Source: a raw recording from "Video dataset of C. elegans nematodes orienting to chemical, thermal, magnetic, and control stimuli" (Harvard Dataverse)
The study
The authors compare the behavioural strategies of groups of C. elegans in chemical, thermal or magnetic gradients and in control conditions, using centroid tracking of filmed animals.

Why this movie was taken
It is one of many assays, one movie each, recorded for tracking; it was not chosen for what it shows. Nominally 20-30 wild-type (N2) day-1 adults, raised at 25 C, are placed in a droplet at the centre of a 10 cm square of agar, at about 23 C. A 0.5 C/cm gradient (20 to 25 C edge to edge) is present throughout; its direction in the image is unknown. Worms can leave the droplet only once it is absorbed, at an unrecorded time. USB microscope, greyscale, no fluorescent marker: worms are small bright curves that merge when clumped and may leave or re-enter the view. Only the central ~36 mm is seen (about 56 µm/pixel, inferred). 360 frames, 5 s apart, about 30 min (inferred); body undulations are not resolved. Background subtraction dims static objects, including worms that stay put, and leaves dark halos around clumps. Fixed rings, lines or spots are taken to be plate features, reflections or marks of unknown meaning.

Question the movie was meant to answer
How do the worms move and distribute over time in a thermal gradient, and is there any directional preference?

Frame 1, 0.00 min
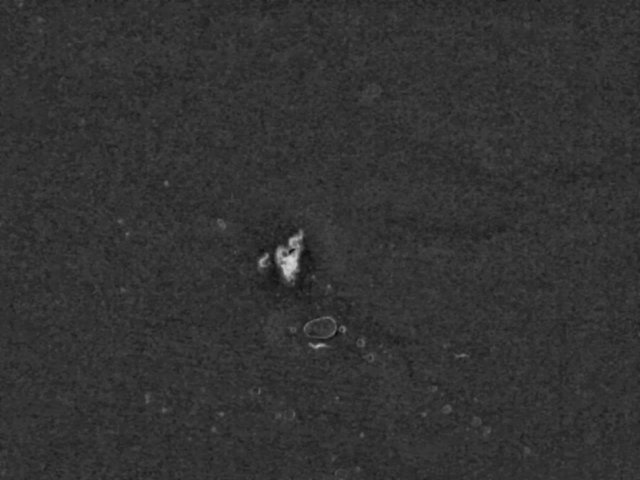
The system is a group of young adult *C. elegans*, each about 1 mm long, crawling by dorsoventral bending waves and sensing temperature mainly through the paired AFD neurons. Other work shows that AFD responds to tiny temperature changes above a threshold that adjusts to recent experience, and that downstream interneurons such as AIY alter the rate of reversals and turns and bias the heading. A worm therefore compares temperature over time as it moves. These animals were raised at 25 C and start near the middle of a 20 to 25 C gradient, so a remembered preference would predict drift to the warm side, though positive thermotaxis is often weak and depends on feeding and time off food. The movie can test whether the group spreads evenly or with a bias, but not whether a bias points to warm or cold.

At present the worms have barely dispersed. Most are packed into one clump roughly 3 mm long, too merged to count, with curved bodies protruding from its edge; one bent worm lies just outside. A worm-length curve beneath the oval ring, and a fainter one farther away, may be early leavers. The clump probably reflects confinement by the droplet or its recent absorption, rather than social attraction, since N2 aggregates little.

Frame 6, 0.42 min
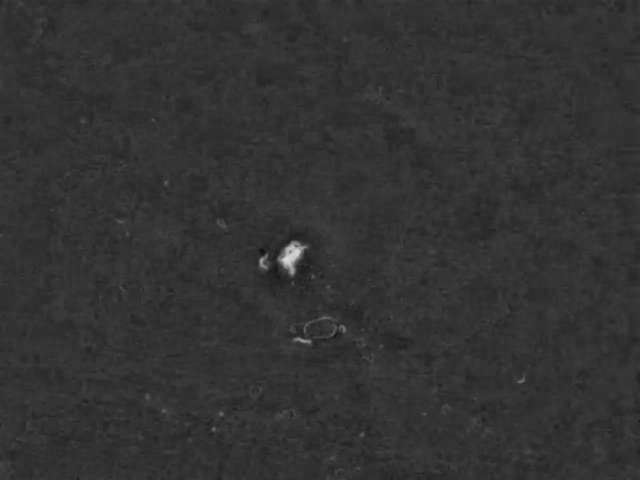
Two worms are already exploring on their own while the main group stays held at the centre. The curves noted earlier as possible leavers are confirmed as crawling worms, though their exit from the droplet was not seen. The worm below the oval ring crawled about 1 mm in the first 5 s, then stayed nearly in place while its body axis swung round, and finally headed back toward the ring. The outer worm moved outward, backed up slightly, then ran about 3 mm farther away in the last 10 s. Both paths fit runs interrupted by reversals or turns, the manoeuvres through which AFD and AIY are known to steer, but two short tracks cannot separate thermal steering from spontaneous turning.

The clumped worms are active: the projecting body was drawn in and the outline keeps reshaping and has shortened, yet none visibly leaves. The bent neighbour flexes without travelling. Surface tension of remaining liquid probably holds them, so their position says nothing yet about thermal preference.

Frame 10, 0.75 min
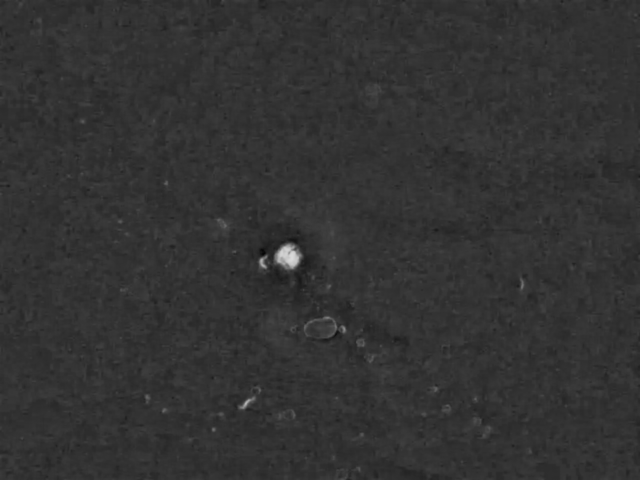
Both free worms are now running, while the clumped group stays confined. The worm below the ring bent sharply into an L early in the interval, then ran away from the clump, covering about 5 mm in 20 s, so its earlier heading back toward the ring was brief. The outer worm gave up its outward course and ran nearly straight for 5-6 mm, mostly sideways relative to the clump and ending slightly nearer to it. Both average roughly 0.25-0.3 mm/s, brisk for forward crawling off food. They head in largely opposite directions, so there is no shared bias yet. Isothermal tracking could produce a long, straight path like the outer worm's, but so could an ordinary run.

The clump drew in its projections and rounded progressively into a compact disc about 1.5 mm across, with no visible departures. A shrinking droplet probably gathers the bodies by surface tension, though active coiling could contribute. The bent neighbour still flexes without travelling.

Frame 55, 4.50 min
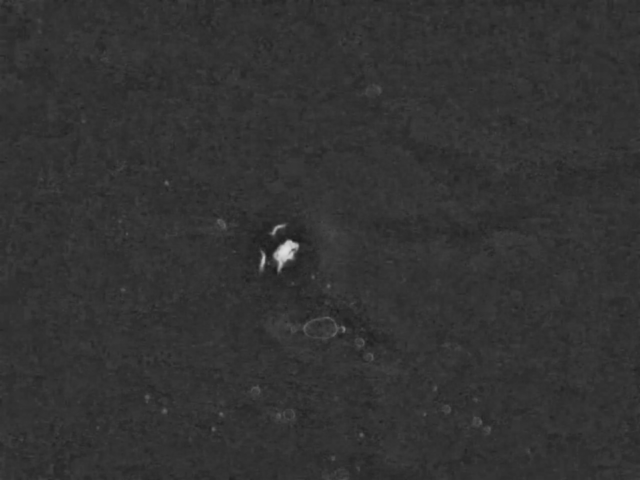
The clump has loosened enough to exchange worms with the agar around it, and one of the two early explorers has come back. The outer worm wandered to the far side of the field, turned there near 2.00 min, and crawled almost 15 mm back at about 0.29 mm/s. It touched the clump at 2.83 min and was then no longer distinct. This long loop ended where it began, so it shows no net thermal drift. The lower worm kept roaming near the lower margin, turned back once, then disappeared there by 2.92 min, probably by crawling out of view.

The compact disc meanwhile gave way to an irregular mass with projecting bodies, so the earlier rounding was reversible. The neighbour straightened but did not travel. From 3.33 min a bent body bridged the gap between it and the clump several times. By 4.00 min a worm lay free about 2.5 mm from the clump's centre; it bridged back by 4.25 min, and a worm was free again at 4.42-4.50 min. Draining liquid would weaken capillary hold and give bending waves traction on agar, but the quick returns suggest that leaving is still easily undone. Most animals remain bound, and the two winding tracks show no shared directional preference.

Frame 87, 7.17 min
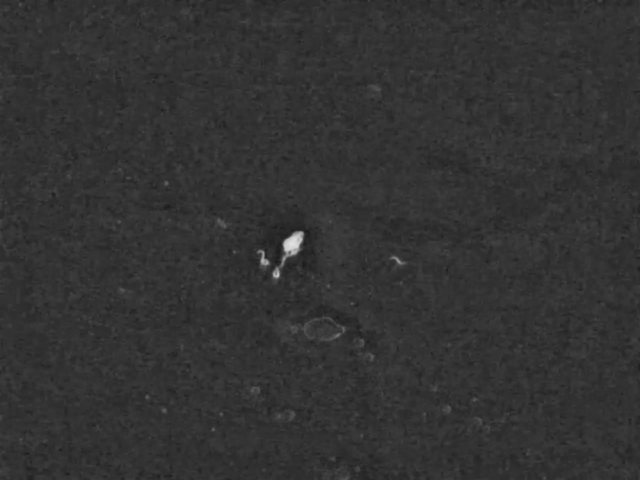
The clump is releasing worms slowly, and most that get out stay at its edge. The worm that lay free at 4.50 min was gone within 5 s, when a body lay between the clump and its neighbour. Over the next minute a body bridged that gap, hooked onto the neighbour by 4.92 min, reached back to the clump, and crossed the neighbour again near 5.70 min. From about 6.00 min the neighbour formed a hook and loop without travelling, probably two worms in contact. Freedom so close to the clump therefore brought exchange rather than an outward run.

On the same side, the clump's projection lengthened into a stalk by about 6.25 min, ending in a small loop more than 1 mm away. Stalk and loop together seem too long for one adult, so probably two or more worms are strung out, held by a remaining liquid film or by body contact.

One worm did break out. It curled at the clump's edge at 6.83 min on the side away from the stalk, lay clear of it at 6.92 min, and ran about 5 mm in the next 15 s, roughly 0.33 mm/s, to lie about 6 mm out. Its speed shows that a released animal crawls normally at once, so confinement rather than poor health holds the others. One departure shows no thermal bias.

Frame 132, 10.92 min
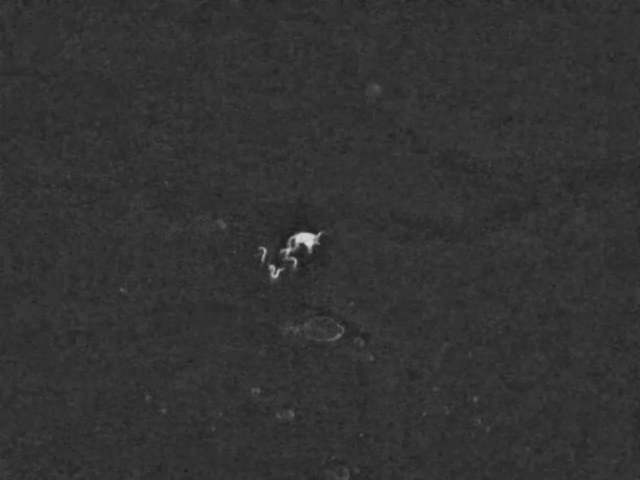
The droplet's hold is now failing more decisively, although worms still return to it. The looped worm stayed coiled until about 10.6 min. By 10.92 min the bodies there have unfolded into deep bends, several curved worms replace the stalk, and others project from the far side. This supports the earlier guess that stalk and loop were separate animals. Near-simultaneous release along the stalk suggests the liquid film thinned below what could pin the bodies, though active pushing could also contribute.

Freed worms behave differently. The lone runner covered about 8 mm in the first 40 s, then zigzagged at a similar pace, so it gained ground more slowly; it reached the field edge by 8.75 min, lingered there and was gone by 9.25 min. The hooked neighbour split into two bodies at 9.25 min, confirming the suspected pair. One stayed, while the other shifted only about 1 mm and came to rest against the looped worm by 10.17 min.

Another worm was drawn out of the clump at 9.17 min, lay free by 9.33 min, circled it at 1-2.5 mm and touched the stalk again at about 10.5 min. This round trip shows that escape is not yet dispersal; moisture, contact or tight turning could bring a worm back. Local release still dominates, so thermal bias cannot be judged.

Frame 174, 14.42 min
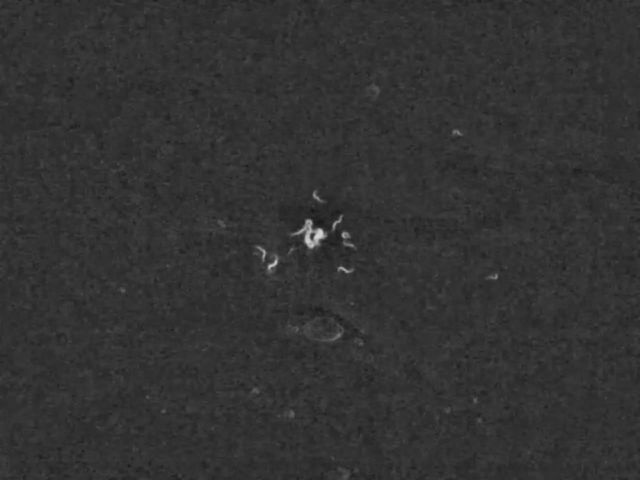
The group is passing from confinement to dispersal: about nine worms now lie free, and the clump has shrunk to a loose knot opening at its middle. Release came in bursts. By 11.50 min several worms had emerged on the side facing away from the stalk. The remaining bodies re-formed a compact disc by 12.08 min, loosened again from 13.25 min, and shed about three more on the same side after 14.08 min. Surface tension in the last liquid probably still gathers them between escapes, although entangled bodies could do the same. The clump's centre has also crept more than 1 mm toward the burst side since the start, so the mass is slowly displaced as well as thinned.

Two leavers now lie about 10 mm out. Their winding tracks added up to roughly 23 mm each at about 0.13 mm/s, slower than the early runs as well as less direct. In other work, worms recently off food turn often and search locally before ranging wider (PMC4358340), which could explain this, as could residual moisture.

The worms at the former stalk also separated by 12.25 min. One of them crawled toward the oval ring, came back, and arced round the clump to the burst side by 14.42 min; another may have gone round the opposite way. Exit position therefore explains most, but not all, of this growing lopsidedness, and temperature remains possible.

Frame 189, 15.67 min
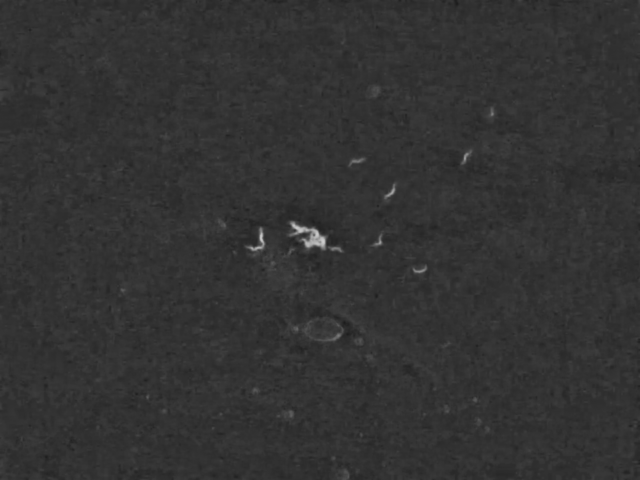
The free worms are now spreading from local search into wider exploration, but few if any new animals have been released. Six roam on one side of the clump, about 4-12 mm out, as several that had lingered within 3-4 mm move outward. One distant worm crawled nearly 4 mm back toward the clump, turned, then ran a broad arc at roughly 0.2 mm/s. The other distant worm barely travelled after its first 15 s and coiled briefly. Such alternating runs and turns help explain the low net speeds of the free worms.

The clump opened into a ring, closed, then stretched into a ragged mass with projecting bodies; one worm beside it seemed to rejoin. The two worms on the opposite side came into contact and shift little.

The lopsided spread is now clearer and could reflect thermotaxis, but most of these worms emerged on that side and one reversed course. At least one, however, had come round from the stalk side, so a shared exit does not explain every animal there.

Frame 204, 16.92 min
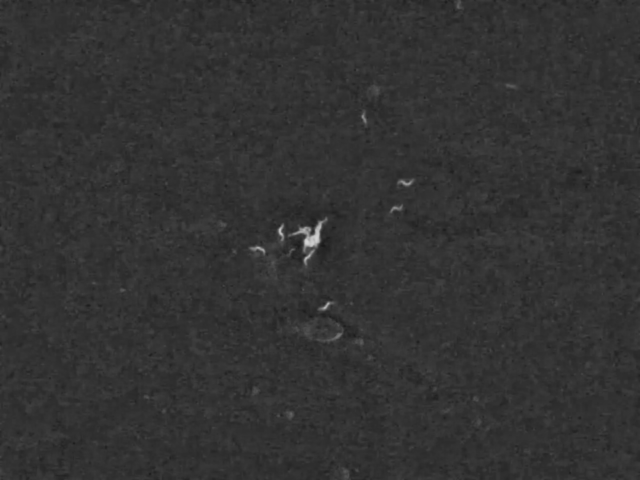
Worms are now moving both away from and back toward the clump, so dispersal is not a steady outward flow. Two or more bodies detached along the clump's edge near 16.34 min, or arrived there, but the number of free worms is about eight at both ends of the interval and the clump is not clearly smaller. Some leavers rejoin it: the long-contacting pair separated by 15.84 min, and the one that crawled away rounded the clump and merged with it by about 16.2 min, while its partner barely moved. Their contact was therefore not lasting entrapment of both. Turning during local search could bring worms back, with moisture or body contact holding them briefly.

Farther out, one worm ran about 7 mm in 40 s to the field edge, then stopped there, still partly in view at 16.92 min. The other distant worm went outward, returned, paused about 20 s, then moved outward again. Another crawled from near the clump toward the oval ring. This mixture of headings weakens the earlier impression of widening drift to one side. A weak thermal bias remains possible, but reversals and local search dominate here.

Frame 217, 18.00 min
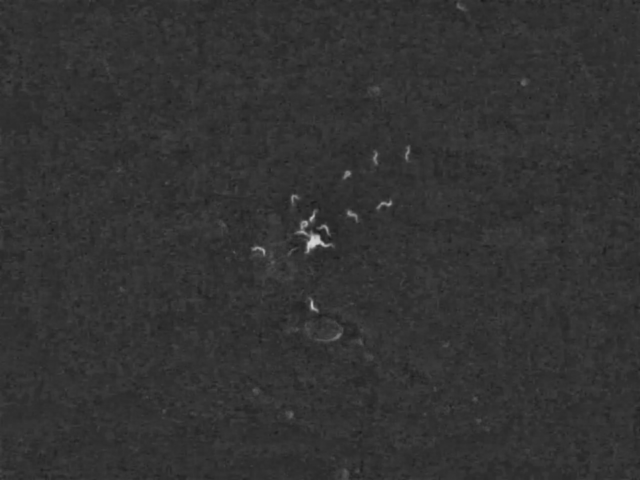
A fresh burst of worms is escaping, again mainly on the side facing away from the oval ring. Bodies spread from the clump like spokes at 17.25 min; by 17.50 min about three lay free there and the rest had drawn back into a compact disc, which then opened again. About eight worms are now clear of the clump, with three or four more loosening beside it. The repeated cycle supports a remaining liquid film that regathers bodies after each escape.

Contact alone holds worms poorly: two roaming worms touched at 17.09 min and parted within 10 s. The worm by the ring crawled to within 2 mm of the clump, lingered, then returned without joining, which argues against strong attraction to the group.

One new leaver ran outward, while an outer worm came about 2 mm inward. The motionless member of the former pair still has not travelled. Six worms occupy the burst side, but shared exit position explains this as well as thermotaxis does.

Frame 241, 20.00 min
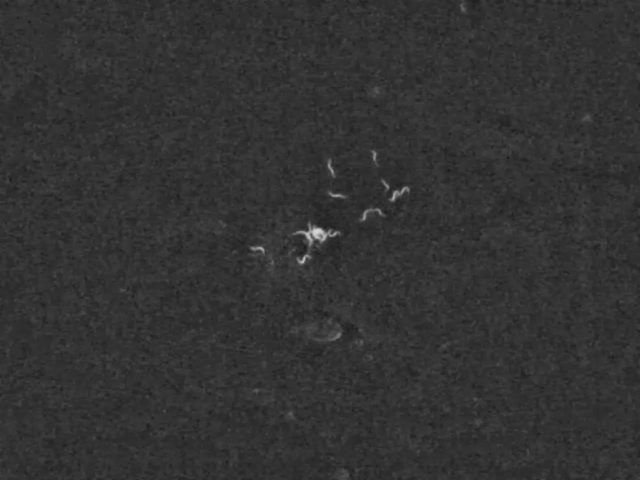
Local search now dominates the free worms, and the latest burst has not become an outward wave. About six near worms stayed on the burst side until 19.6 min, and the outermost of them, almost 7 mm out before, came inward. They cross paths, touch in pairs by 18.34 min and in a chain by 19.17 min, then mostly part within tens of seconds, which suggests frequent turning in a small area rather than lasting aggregation. Residual moisture there could also slow dispersal.

A small new release then followed: between 19.67 and 19.92 min about three worms left the clump, two of them outward at its edge and another along the same path as earlier leavers. About eight now lie 2.5-5.5 mm out, so the crowd there reflects fresh escapes as well as worms that turned back.

One distant animal wandered in an arc about 15-17 mm out, showing that longer runs remain possible. The worm by the ring ran straight to the clump at about 0.25 mm/s and reached its edge by 18.25 min, which weakens my earlier argument against attraction. A body looped just below the clump soon after, on the other flank, so it was probably a different worm.

The clump rounded up, then spread arms again, so regathering continues. The stationary former partner keeps its bent posture, perhaps injured or stuck. None of this supports progressive thermal drift.

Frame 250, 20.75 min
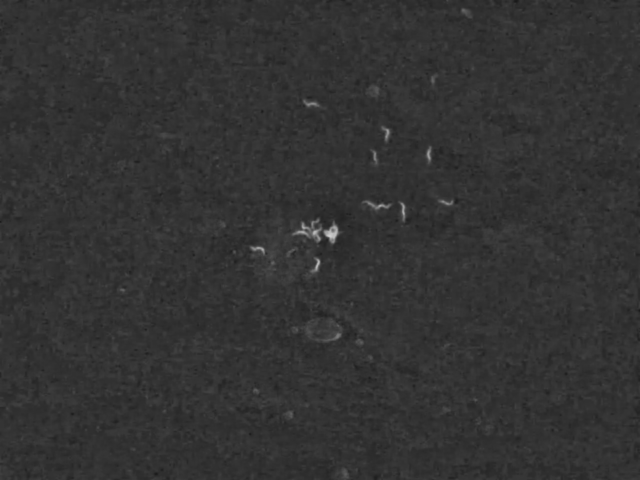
The clump is breaking up, and worms on the burst side are moving outward again. Its bodies loosened into an open mesh by 20.34 min, curled into a ring at 20.50 min, then separated into a tight knot and a looser group of about five bodies. A shrinking liquid film may have split and regathered only some worms. Because the knot formed toward the burst side rather than at the old centre, body-to-body holding is also plausible.

About nine worms now roam that side, several at 7-8 mm, against 5.5 mm at most among this near group at the start. One ran outward at about 0.2 mm/s to almost 11 mm, while another covered about 3.5 mm before turning sideways. Brief coils at 20.17 and 20.50 min resemble omega turns, the deep bends that redirect a run, though 5 s sampling cannot confirm this.

Dispersal has therefore resumed, in fanned-out headings that favour exploration over a shared thermal course. The bent former partner still has not moved.

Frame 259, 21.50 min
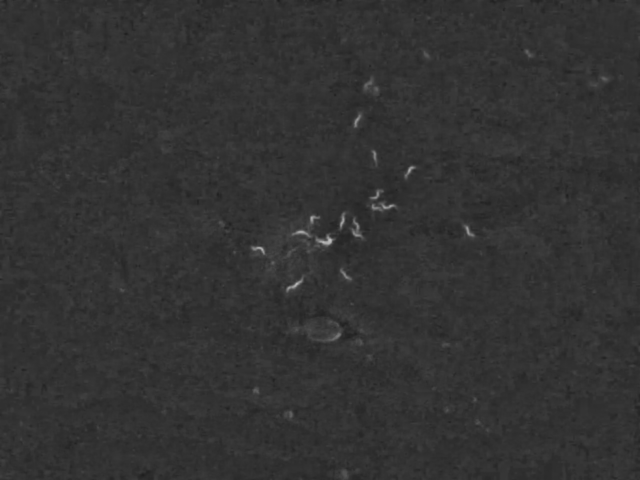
The clump has now come apart almost completely, and its members are crawling freely. The knot and looser group merged again by 20.84 min, then strung out into a chain from 21.00 min, and worms peeled off until only two or three touching bodies remain. No compact disc re-formed, so the liquid film has probably absorbed beyond what can regather them. An arched worm stayed put as the others left, so not all of them respond to release.

Roughly 18-20 animals are distinguishable. Two ran outward on the burst side at about 0.25-0.3 mm/s, but another left toward the oval ring, and at least one distant worm came back inward. A worm that coiled at 20.84 min then ran about 5-6 mm, supporting the omega-turn reading.

One burst-side worm, like the bent former partner, has not moved. Most free animals are still on the burst side; thermotaxis or a shared exit route would fit, though the mixed headings argue against strong steering.

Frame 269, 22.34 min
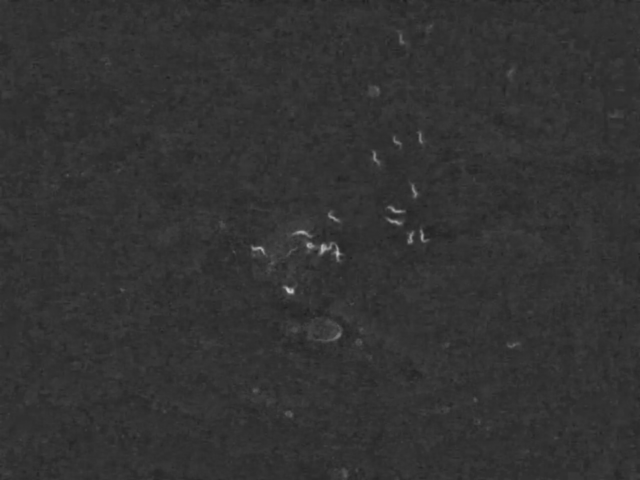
The old clump site still releases worms in file but also draws at least one back, so the break-up is not yet clean dispersal. By 21.92 min three worms were strung nearly end to end on the burst side. They then fanned out, and four now form two close pairs about 4-5.5 mm from the site. A shared exit path, perhaps a moist track, explains this corridor without a common thermal heading.

A worm that had crawled toward the ring turned and probably rejoined the remnant. This now holds about three or four touching bodies, one tightly coiled, but no compact disc, so contact seems to hold them more than liquid. Below it, a worm curled up without travelling and stayed curled for about 15 s, longer than a typical omega turn.

The immobile burst-side worm was touched by a passing worm, which moved on. The arched worm and former partner also stay put. A distant worm ran at about 0.25 mm/s toward the ring side, then doubled back briefly, so headings remain mixed.

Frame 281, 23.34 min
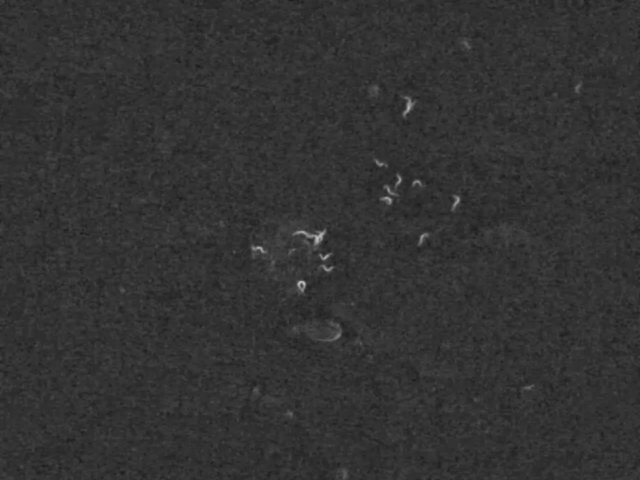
The last remnant has disentangled, but its worms are searching locally rather than dispersing. The knot still seen at 22.67 min opened into mostly separate, crawling bodies by 23.17 min, so contact held them only briefly. They stayed within about 2-3 mm of the site, and by 23.34 min probably two were touching the arched worm, which has not moved.

The worm below the site straightened, coiled and looped again with little net travel. That repetition is unlike a single omega turn; it could be local turning, residual wetness or impaired movement.

On the burst side, five worms converge loosely 4-6 mm out, while probably one ran at nearly 0.3 mm/s to an encounter with another about 10 mm out. One worm there, probably the one I called immobile, swings its body without travelling, so it is alive. The distant ring-side worm came inward, ran outward at about 0.25 mm/s, then turned back. Reversing courses like these show no steady thermal heading.

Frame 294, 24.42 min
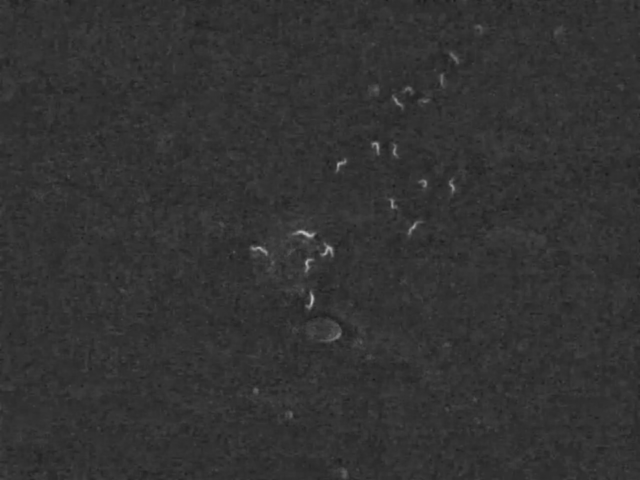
The worms on the burst side are spreading out again, and the animal that kept coiling below the old clump site has finally begun to travel. That worm coiled and half-opened repeatedly until about 24.09 min, then straightened and moved about 1 mm toward the ring. Its immobility was therefore not lasting impairment; it was probably repeated turning or residual wetness.

The loose group of five separated. One member crawled sideways about 3 mm, then doubled back. Another worm ran outward at about 0.2 mm/s toward the distant pair, while one worm left the site and covered roughly 5 mm in 30 s. A site neighbour instead curled and rejoined the others there, showing that release and return still coexist. The arched worm stays put, and probably not alone: its outline is clearly longer than one body, so another worm seems to lie along it. The former partner has not travelled either.

The distant ring-side worm ran outward and probably left the view by 23.84 min. About a dozen worms now occupy the burst side, a clear asymmetry. Shared exit direction, tracks left by earlier worms or weak thermotaxis could explain it, and worms lost elsewhere go uncounted.

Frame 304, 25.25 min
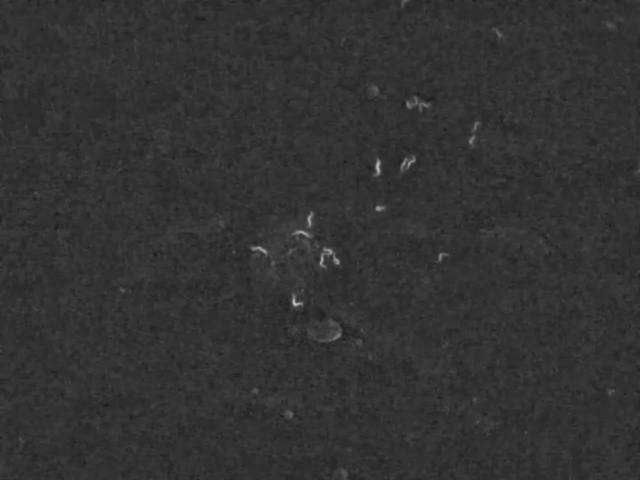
The burst-side worms have slipped back from spreading into local encounters, so the dispersal noted at 24.42 min was brief. Four to five that had been moving separately drew together 5-7 mm from the site, formed a chain by 25.00 min, then partly separated, leaving at least one pair side by side. Farther out, one worm turned inward at roughly 0.2 mm/s and met another moving outward; they were still together about 25 s later. Crawling in a shared narrow area makes such meetings likely, and moisture or tracks may prolong contact; lasting social aggregation is not needed.

Exploration continues alongside this: one worm ran outward at nearly 0.2 mm/s to the field edge. Another moved sideways, stopped, coiled tightly at 25.09 min and reopened, consistent with an omega turn but without a resumed run.

At the site, worms gathered against the arched animal and loosened again, one emerging beyond it. The arched worm and former partner stayed put. The worm near the ring moved less than 1 mm and bent into an L, so its recovery remains limited. These opposing courses give no new support for thermal steering.

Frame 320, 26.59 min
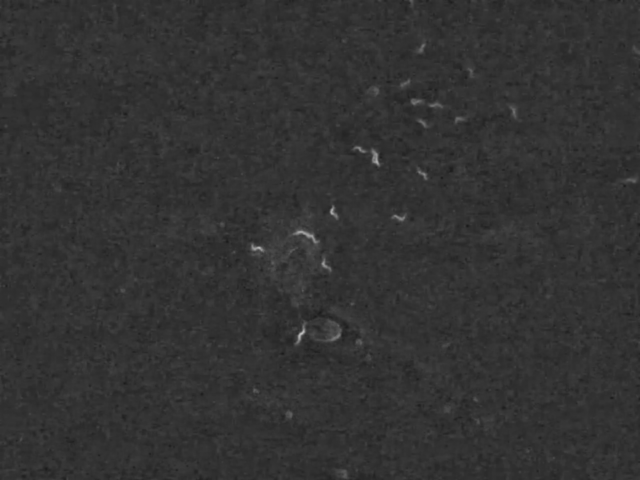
The outer burst-side worms are spreading again, with about eight now 10-14 mm from the old clump site, against about five before. The pairs that had formed there mostly parted within 25 s, supporting brief encounters rather than aggregation. The worm that coiled at 25.09 min did resume a run after all, covering roughly 7 mm in 40 s toward the outer group, which strengthens the omega-turn reading.

Nearer in, one worm left the site at nearly 0.2 mm/s and probably joined another about 6 mm out; they stayed in contact for some 40 s. Another site worm probably crawled onto the arched animal, which still stays put.

The animal below the site coiled tightly again, then straightened by 26.17 min and moved about 2 mm past the ring's edge, its best progress so far. The former partner changed its bend without travelling, so it is alive but perhaps still stuck.

Outward drift on this side is compatible with thermotaxis, but shared exit direction and undirected exploration still explain it.

